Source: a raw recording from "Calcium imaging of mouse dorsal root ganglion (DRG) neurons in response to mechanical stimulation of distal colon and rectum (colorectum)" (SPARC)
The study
The authors image whole mouse dorsal root ganglia (DRGs, T12 to S1), still connected ex vivo to the colorectum, to characterise which sensory neurons respond to mechanical stimuli (distension, mucosal shear) and then to chemical stimuli, and where they lie.

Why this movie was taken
It is one of many recordings, not selected for its content, and may be uneventful. It shows the L6 DRG of a male mouse, 18.7 weeks, zymosan group. VGLUT2 sensory neurons express GCaMP6f (brighter when calcium rises); only a small share of a ganglion's neurons serve the colon. The stimulus, read from the file name, is fluid flow along the colorectal lining (mucosal shear); its onset is not recorded. Top: widefield fluorescence, reduced in size. Bottom: same field, aligned, showing each spot's rise over baseline relative to its surroundings (black none, white 7%), lightly smoothed in space and time. This panel hides field-wide changes; focus shifts, movement or drifting debris can light it up, and rings or crescents during tissue shifts are probably dust. 175 frames, one kept in 12 of 2100, so brief events can be missed. No time stamps (complete recordings in this series last about 30 to 35 s); scale not recorded.

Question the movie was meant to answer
Do any neurons in this ganglion change calcium during the recording, and if so which, when and for how long?

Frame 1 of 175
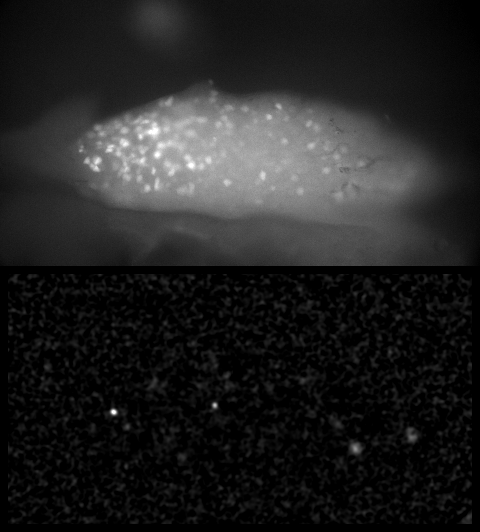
The L6 ganglion holds the cell bodies of sensory neurons whose axons run one way to the periphery and the other to the spinal cord. A small share end in the colorectum, where fluid shear along the lining can open mechanically gated channels and trigger action potentials. When spikes reach or invade a soma, voltage-gated calcium channels open and GCaMP6f brightens within tens of milliseconds, then fades over several hundred milliseconds or more as calcium is pumped out and buffered. The experiment asks which VGLUT2 somata do this during flow, in a zymosan-group animal whose afferents may be sensitised.

Most neurons look quiet now. The crowded bright somata at one end show resting fluorescence, set by reporter expression, basal calcium and focal depth, and nearly all are dark in the change map. Four sites already stand above baseline: a compact one within that crowded group, a weaker compact one near the middle of the ganglion, and two broader ones toward the sparsely labelled end, whose blur would fit deeper neurons. They may be spontaneously active, already driven by flow or still recovering from earlier firing, but drifting debris or a focus offset could also do this. One frame cannot separate these; a calcium transient should decay while staying on a fixed soma.

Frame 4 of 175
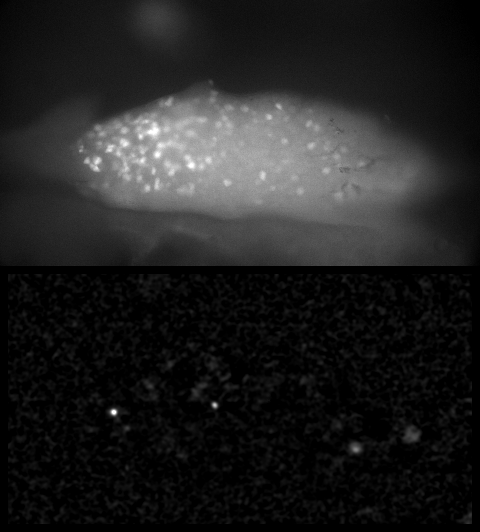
No additional neuron clearly begins a calcium response over this interval, probably about half a second. The two compact sites, one among the crowded somata and one near mid-ganglion, stay fixed and barely fade. A GCaMP6f rise from one spike would usually have declined noticeably by now, so if these are neurons, repeated firing or slow calcium clearance would better explain the plateau. A baseline offset from slight movement or focus drift would look just as steady, so neither can yet be called a shear response.

The two broad sites are less convincing as neurons. The one nearer mid-ganglion dims slightly and lies beside dark strands on the ganglion surface, so shifting debris could produce it, which weakens the earlier deep-neuron reading. The outer one spreads and becomes uneven without a distinct soma beneath it. Faint patches among the crowded somata remain too weak and diffuse to count as firing.

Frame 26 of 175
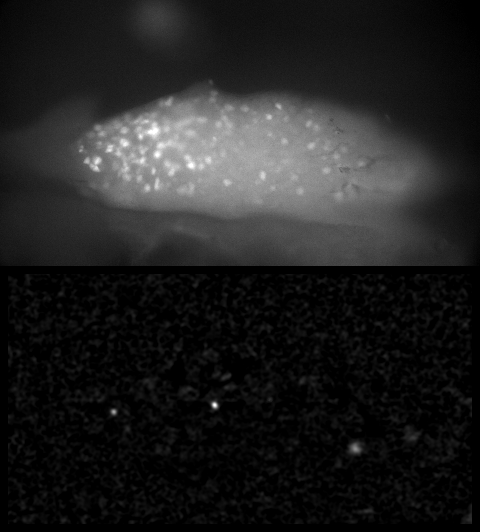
The mid-ganglion neuron is now probably in a second bout of firing. Its calcium signal sinks over the first two to three seconds, then climbs again to its brightest yet, while staying on one fixed point where a small soma is now faintly visible. A fall followed by a renewed rise fits calcium clearance and then fresh entry through voltage-gated channels as new spikes reach the soma.

The compact site among the crowded somata instead fades steadily over roughly four seconds. That is slow for the GCaMP6f decay after one spike, so tapering repetitive firing or slow calcium extrusion is more likely. Because the two sites move in opposite directions, a shared focus offset, which I left open earlier, now explains them less well. Without a flow onset, ongoing activity and a shear response remain indistinguishable.

The broad site beside the dark strands persists and its outer neighbour fades, neither with a clear neuronal time course. Nearly all other somata stay quiet.

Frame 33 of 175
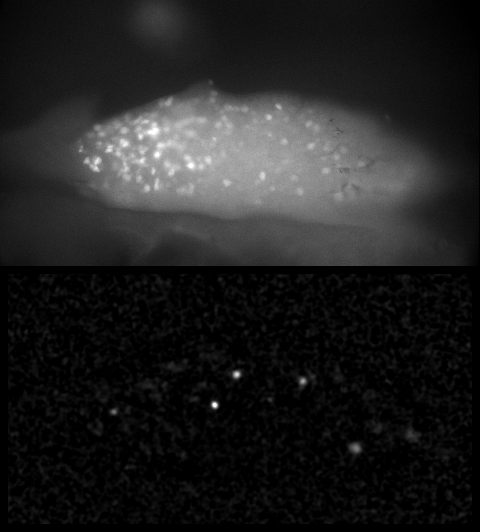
A neuron near the upper edge of mid-ganglion starts to fire just as the ganglion begins to shift. It is absent until about frame 31, then climbs over roughly 0.5 s as a compact spot between two resting somata, where a cell body becomes visible in the raw image while those neighbours stay unchanged. A rise that fast, in one cell only, fits a burst opening voltage-gated calcium channels and is hard to explain by refocusing. From the same moment the whole ganglion, steady until now, makes repeated displacements of a small fraction of a soma's width. Other shear recordings of this series also begin to shift near this point, so flow has probably just started and is tugging on the attached tissue, which makes this cell a candidate shear response.

A second site, toward the sparsely labelled end, builds up over somewhat under a second. It had already flickered weakly, and no distinct soma stands out there, so irregular firing in a deeper neuron or slow focus drift are both possible.

The mid-ganglion neuron stays high, so its firing probably continues, while the site among the crowded somata keeps fading. Both were raised before the tissue moved, so neither was started by this flow. The broad site by the strands stays nearly constant, still without a neuronal time course.

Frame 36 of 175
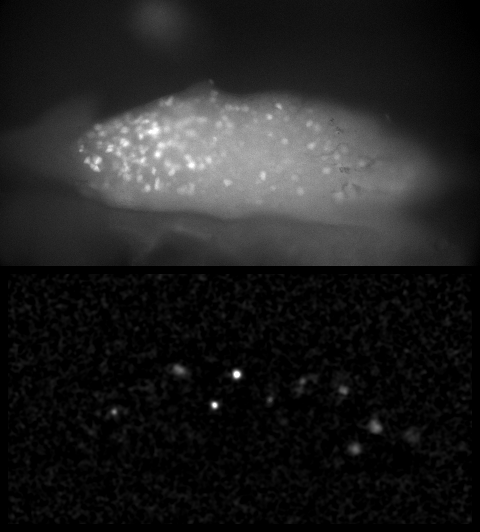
The abruptly activated neuron near the upper edge of mid-ganglion is probably still firing. Its calcium signal climbs further over the first 0.2 s or so, then holds at about 23% above its surroundings on the same compact soma. A single spike would usually peak and begin to fade within this half second, so a train of spikes that keeps calcium entry ahead of clearance fits better. The mid-ganglion neuron also stays high.

Several weaker sites emerge almost together: one at the upper margin of the crowded somata, two beside the dark surface strands and a faint one between. Shared afferent drive could recruit neurons this way, but most are broad, and they rise just as the ganglion, now moving, shifts the strands and nearby somata. Tissue displacement is the likelier cause, perhaps from the same flow that drives the upper-edge cell.

The site I called a probable slow-building neuron now fades and breaks into an uneven patch, so its firing is less certain than I suggested.

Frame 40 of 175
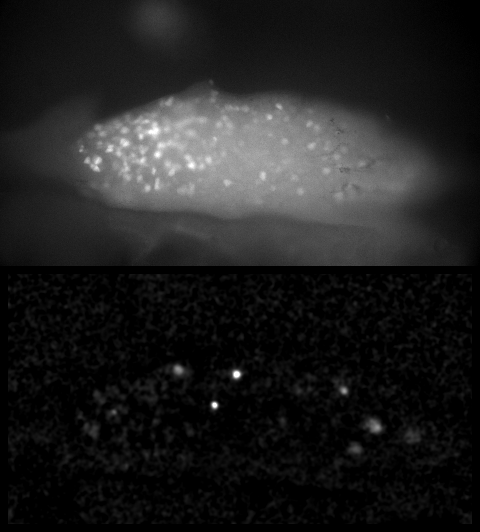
The two compact neurons, one at mid-ganglion and one near its upper edge, are probably still firing. Both hold a strong calcium signal for another 0.7 s or so on fixed points, and the mid-ganglion soma shows as a small bright spot in the raw image. Such plateaus fit spike trains whose calcium entry balances extrusion.

The weaker sites that emerged together now diverge. The faint ones between mid-ganglion and the strands fade within about half a second, which a brief transient or a passing tissue shift could equally explain. The sites at the upper margin of the crowded somata and beside the strands persist, but still lack a clear neuronal time course.

Faint, diffuse patches then spread across many crowded somata at once. The whole field loses light at the same moment, about 3% over the ganglion and over 10% in the empty bath, so this is a lighting change rather than shared firing: removing stray background makes bright somata look relatively brighter. The compact site among them keeps a third or so of its starting rise, so its calcium is falling but not yet back to baseline.

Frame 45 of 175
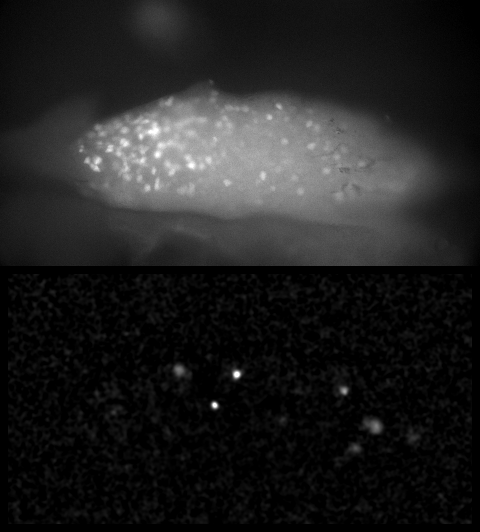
No new neuron clearly starts firing over roughly the next second, while the two compact neurons, at mid-ganglion and near its upper edge, probably keep firing. Both stay bright on fixed somata, although the upper-edge one softens slightly by the end. Its elevation has now lasted about two seconds since its onset, longer than GCaMP6f usually takes to fade after one spike, so continued calcium entry or unusually slow clearance is needed.

The faint patches over the crowded somata sink together within about half a second, along with a diffuse haze extending over tissue beside the ganglion. The lost light returns to the whole field, empty bath included, at the same moment, so the patches came from that brief dimming and say nothing about calcium.

The broad sites at the upper margin and beside the strands dim only a little. They appeared when the ganglion began to move and it has not returned to rest, so a lasting tissue offset fits them better than sustained calcium in deeper neurons.

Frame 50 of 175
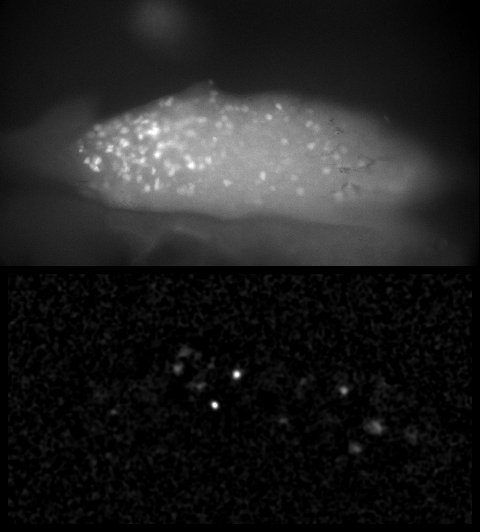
The upper-edge neuron is probably starting to slow its firing, while the mid-ganglion neuron keeps going. Over nearly another second the upper-edge cell's rise slips from about 21% to 18% above its surroundings, a change mostly hidden by the display ceiling, whereas its neighbour holds steady at about 13 to 14%. After about three seconds of elevation, spikes in the upper-edge cell probably still admit calcium, but slightly more slowly than it is extruded.

The broad site at the upper margin of the crowded somata now looks less like a neuron. It fades slightly, then within about 0.2 s breaks into several weak, uneven patches, some over tissue that was dark just before. Calcium in one soma should decay in place, so slight movement or refocusing explains this better. The two compact signals keep their position and shape through that shift, which strengthens their reading as somatic calcium.

The sites beside the dark strands dim slowly, which could be calcium clearance or a relaxing tissue offset. No new neuron convincingly starts firing.

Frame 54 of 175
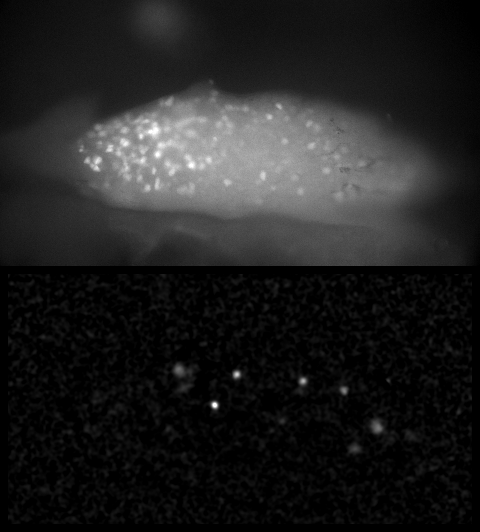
The site between mid-ganglion and the dark surface strands that lit up and faded about four seconds ago is active again. Its calcium signal grows from a faint patch into a distinct spot over roughly 0.7 s, at the same place as before. A stepwise build-up that returns to one point would fit a deeper neuron firing in separate bursts, each adding calcium faster than it is cleared. No separate soma stands out there in the raw image, and the tissue is still moving, so a local focus change remains possible.

The neuron near the upper edge of mid-ganglion now softens clearly, to under two thirds of its peak rise, while its mid-ganglion neighbour stays bright. This divergence suggests slowing spikes and net calcium clearance in that one cell, rather than a shared focus change. If flow is driving it, this would be adaptation to a continuing stimulus.

The uneven patches at the upper margin of the crowded somata gather back into one broad spot, then spread slightly again. That reversal further favours tissue movement over firing. The sites beside the strands change little.

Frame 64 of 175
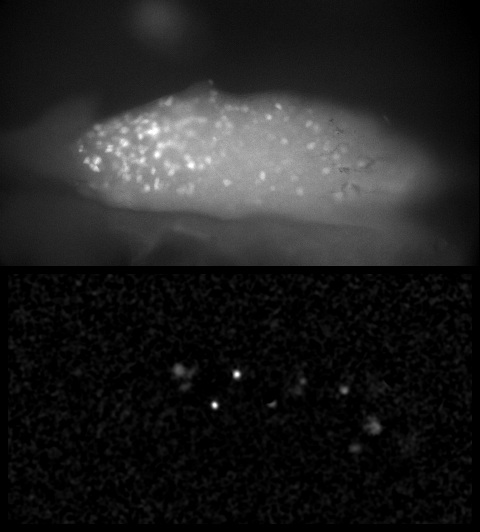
The compact neuron near the upper edge of mid-ganglion probably fires more strongly again. Its calcium signal, which had softened, recovers over the first second or so on the same soma, then holds, as expected if new spikes restore calcium entry faster than extrusion. The mid-ganglion neuron stays high but begins to ease, so it has probably kept firing for several seconds, although slow clearance could prolong its plateau.

The site toward the strands that returned a moment ago peaks near mid-interval, then falls over about 0.7 s into two weak patches. That pace suits calcium clearance after a burst, and a second rise and fall at one fixed point makes a neuron more likely there, although the site at the upper margin of the crowded somata spreads again at the same time, so tissue movement may contribute.

A small crescent also appears between mid-ganglion and the strands. Dust can look like this when tissue shifts, but the underlying fluorescence is brightening as a rounded, soma-sized patch, so it may be a neuron beginning to fire. It is too weak yet to tell.

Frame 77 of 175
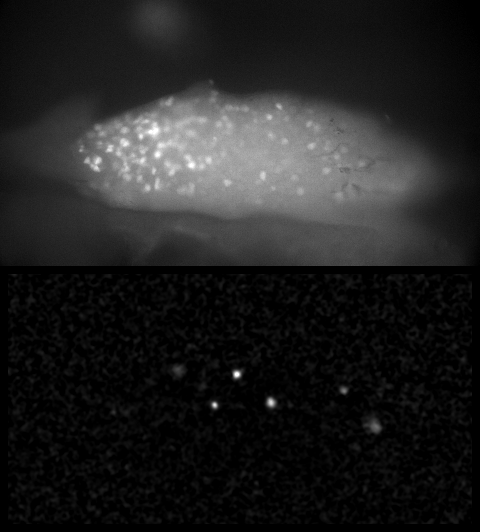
The neuron between mid-ganglion and the dark strands now probably starts to fire in earnest. Its calcium signal grows slowly from the small crescent over about two seconds, then strengthens sharply within the last 0.4 to 0.6 s into a compact, round spot. A soma barely visible before now stands out there in the raw image, which supports a neuron over dust. Sparse spikes followed by a burst could produce this slow-then-fast rise, as voltage-gated calcium entry overtakes extrusion, though slight refocusing might contribute to the early crescent. The ganglion has been moving for several seconds, so if this cell answers the flow it does so late.

The mid-ganglion neuron gradually dims while the upper-edge neuron stays bright, suggesting that only the former is slowing its firing and clearing calcium. These separate time courses argue against a shared focus change.

The broad sites at the upper margin and near the strands mostly weaken, and the lowest nearly disappears, still without clear neuronal kinetics.

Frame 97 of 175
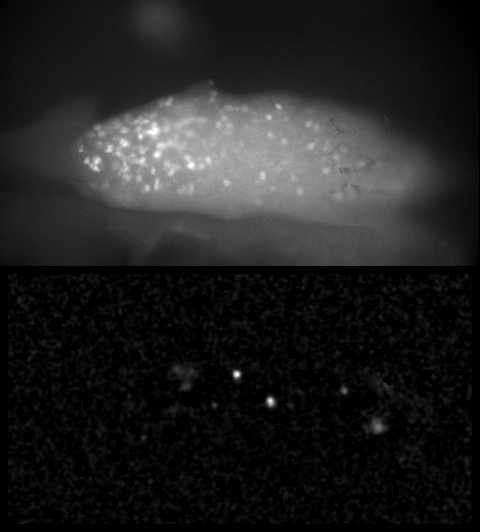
The mid-ganglion neuron is probably ending its long bout of firing. Its calcium rise falls steadily over about three and a half seconds, from about 9% to 3% above its surroundings. As GCaMP6f alone would usually fade faster, spikes probably taper off while pumps extrude calcium, though slow clearance after an abrupt stop would look similar. The tissue is still moving, so if flow continues, this cell is following its own schedule.

The recently activated neuron, between mid-ganglion and the dark strands, strengthens for about a second, then dims slightly but stays high. The upper-edge neuron holds its plateau, now for some 11 seconds since its onset and little changed in true amplitude, so it probably keeps firing. Three somata following separate courses cannot be explained by one focus change.

The broad site at the upper margin of the crowded somata fades, then returns as uneven patches just as faint streaks appear near the strands, which again favours tissue movement. No new neuron convincingly responds.

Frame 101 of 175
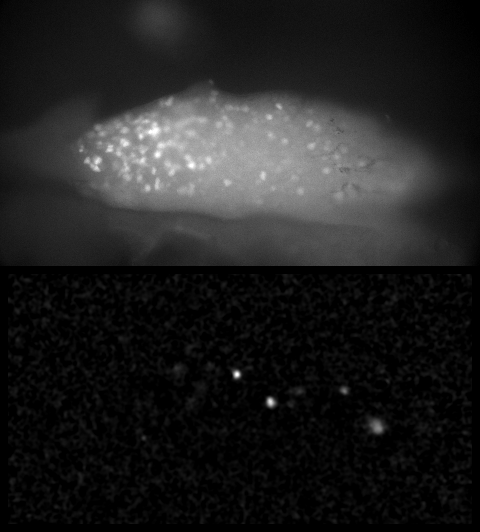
The mid-ganglion neuron has probably stopped firing. Its last faint calcium elevation sinks into the background within about half a second, so extrusion and buffering seem to have caught up with any remaining entry.

The other two compact neurons, at the upper edge and between mid-ganglion and the strands, stay strongly elevated on fixed somata. Continued spiking probably sustains both. Their persistence while the third cell clears its calcium shows that the cells are not switching off together, as they might if a shared stimulus had just ended, although afferents can adapt to flow at different rates.

A faint, elongated patch emerges beside the more recently activated neuron, toward the strands, over roughly half a second. It lacks a distinct soma, and the broad site at the upper margin of the crowded somata fades at the same time, so a small tissue shift is at least as likely as weak firing. The sites near the strands strengthen only slightly, which does not establish new neuronal activity.

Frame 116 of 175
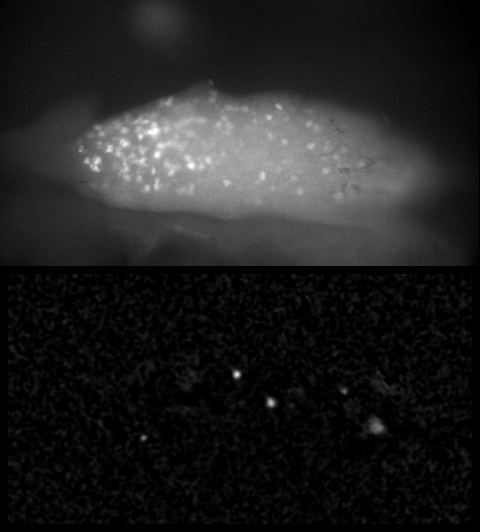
Another neuron, among the crowded somata toward their lower margin, is probably starting to fire. Its calcium signal grows in place from a barely visible point into a small compact spot over two to three seconds, while neighbouring somata stay quiet. A climb this slow suits sparse spikes whose calcium entry slightly outpaces extrusion, though a slow focal creep would look similar while the rise is this small, about 5%. It lies several somata away from the cell that faded early in the recording, so it is a different neuron.

The two established neurons, at the upper edge and between mid-ganglion and the strands, dim over about two seconds, then partly recover together. Both may have slowed and resumed firing, perhaps through shared drive, but a small focus shift could also move them in step. The upper-edge cell has now been elevated for about 15 seconds, so its firing is probably sustained.

The elongated patch fades without neuronal kinetics. Streaks with dark edges come and go at the strands, favouring tissue movement there.

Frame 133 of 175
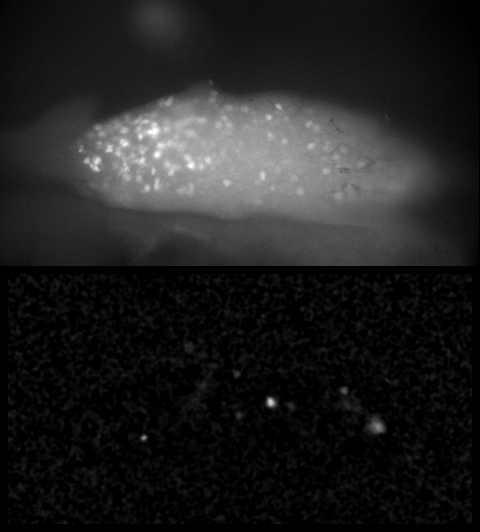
The neuron near the upper edge of mid-ganglion is probably slowing its firing. Its calcium signal flickers for about the first two seconds, then drops over the last second to about half of its recent level, though it stays well above baseline some 18 seconds after its onset. Spikes have probably become sparser, letting extrusion and buffering overtake calcium entry for now.

The neuron between mid-ganglion and the strands instead brightens by mid-interval and stays high, probably through renewed or faster firing. This divergence weakens the shared drive or focus shift I considered for their earlier joint dip. The cell at the lower margin of the crowded somata gains slightly and then holds a small elevation on one spot, which supports weak sustained activity over a passing fluctuation.

A faint compact spot emerges between the mid-ganglion neuron and the cell toward the strands, toward the lower side. It is a separate point from both and still too weak to count as firing. An uneven band by the crowded somata comes and fades like tissue movement, while the broad site near the strands barely changes. The ganglion is still moving, so flow has probably not yet stopped.

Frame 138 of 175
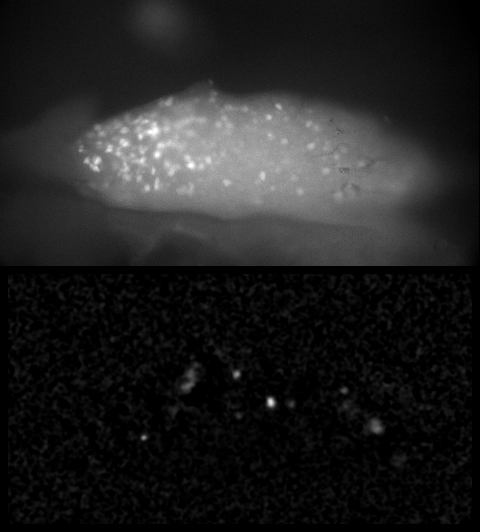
The neuron near the upper edge of mid-ganglion is probably firing more strongly again. Its calcium signal lingers for about half a second at a third or so of its earlier plateau, then climbs over the last 0.4 s or so into a compact spot on the same soma, back to about two thirds. New spikes reopening voltage-gated calcium channels would explain this. Calcium never returned to baseline in between, so this looks like firing that dipped and recovered rather than a full stop.

An uneven band condenses and brightens beside the crowded somata over the same interval, changing shape as it does so. This looks more like tissue movement than firing, and a small focus shift could contribute to the neuron's rise. The neuron between mid-ganglion and the strands stays high, however, and the lower-margin cell keeps its weak elevation, so both probably remain active. A faint patch beside the former strengthens slightly, too weakly to call firing.

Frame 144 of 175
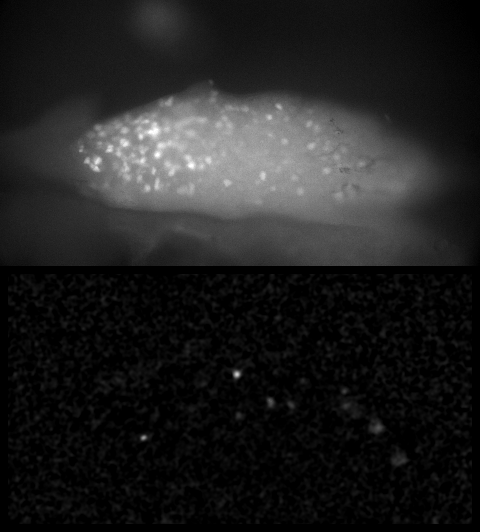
The neuron between mid-ganglion and the strands begins to lose calcium just as the ganglion stops moving. Its signal holds for about the first half second, then roughly halves over the next 0.6 s, and its soma nearly disappears from the raw image, after some 12 seconds of activity. That pace is close to GCaMP6f decay after calcium entry ceases, so spiking may have ended more abruptly here than in the mid-ganglion neuron, which faded over seconds. The displacements that began near the upper-edge cell's onset cease within the same second, as they do near this point in most other shear recordings of this series, so flow has probably just ended and removal of its drive could explain the drop.

The upper-edge neuron meanwhile brightens a little longer on its fixed soma and is only just past its peak at the end. The uneven band beside the crowded somata largely vanishes early, yet this rise continues, so the focus shift I suggested explains it less well. Its calcium outlasts the movement by only a few tenths of a second so far, which does not exclude a flow-driven response.

The lower-margin cell holds its weak elevation. Near the strands, one broad site dims as its outer neighbour strengthens slightly, more like tissue relaxing than firing.

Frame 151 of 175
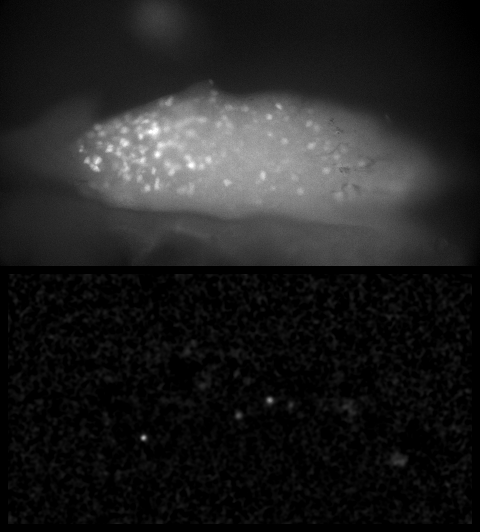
The neuron near the upper edge of mid-ganglion is now losing its calcium, with the ganglion settling after its long period of movement. Its rise falls by about half over this second or so, from some 14% to 7% above its surroundings. If flow stopped just before, its firing has probably slowed or ended with the stimulus while pumps clear the remaining calcium.

Between mid-ganglion and the strands, calcium sinks further for about half a second, then returns as a compact spot within roughly 0.4 s, at about half the earlier strength. It is centred slightly to one side of the main burst, so it may be the same neuron firing again or a small soma overlapping it. With the tissue settling, this looks like activity that does not need the flow. A second compact spot, lower and between this cell and the silent mid-ganglion neuron, stands out more clearly. It was already faintly raised, so this is a strengthening of weak activity in a separate cell, not a joint restart. The mid-ganglion neuron itself stays quiet.

The lower-margin cell keeps its slow rise. One broad site near the strands fades away as the tissue relaxes, while its outer neighbour changes little.

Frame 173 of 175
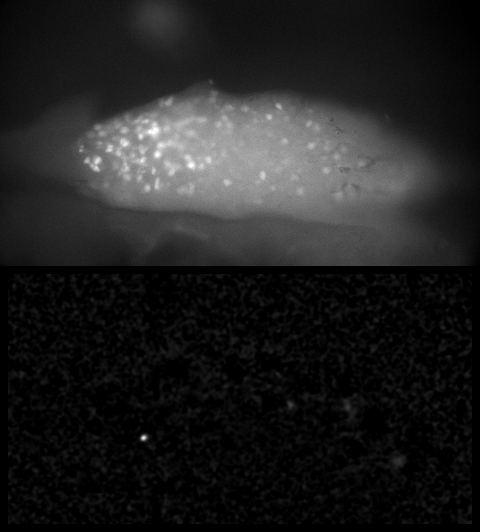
The cells near mid-ganglion fall silent one by one as the recording nears its end. The upper-edge neuron clears the rest of its calcium over about two to three seconds, and the signal between mid-ganglion and the strands holds for just over a second, then goes within about 1.5 s. The mid-ganglion neuron, quiet for about ten seconds, gives one weak, brief rise of about 4% that lasts some two seconds before it too fades, perhaps a short burst; it appears as a faint spot near the edge of the crowded somata. The separate spot below these two outlasts them, flickers weakly and fades in the final second or so. Extrusion has presumably overtaken calcium entry in each, at different times.

The lower-margin cell among the crowded somata instead keeps brightening on its fixed spot and ends as the strongest signal, at nearly 10% above its surroundings. Its firing has probably increased after the tissue settled, so a flow that ended with the movement does not control it. The patch toward the strands becomes slightly more compact and persists, so weak firing there is more plausible than I thought. The faint broad sites near the strands persist without neuronal kinetics.

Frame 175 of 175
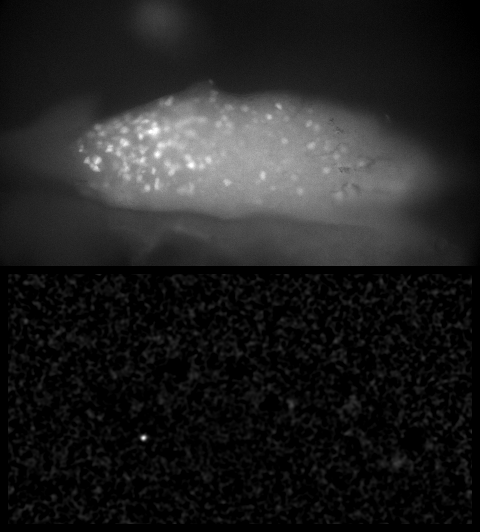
The lower-margin neuron among the crowded somata is probably still firing as the recording ends. Its calcium signal holds on one compact, fixed spot over this last 0.4 s or so, more than 15 seconds after its slow rise began, so calcium entry probably still matches or exceeds extrusion, though unusually slow clearance or focal creep could also hold it up. The recording stops before it declines, so its full duration is unknown.

The neurons around mid-ganglion stay quiet. The faint patch toward the strands and the broad sites near them change little as background grain rises in the final frame, so I read no calcium clearance into that.

Overall, five compact neurons probably changed calcium for seconds at a time, while nearly all other somata stayed quiet. Two were active before the ganglion began to move, and the lower-margin cell went on rising after it settled, which suits ongoing firing. The upper-edge neuron is different: it switched on within about half a second of the movement starting and faded after it stopped. If that movement marks the flow, this cell is the best candidate for a shear response, and the late-starting cell toward the strands a weaker one.

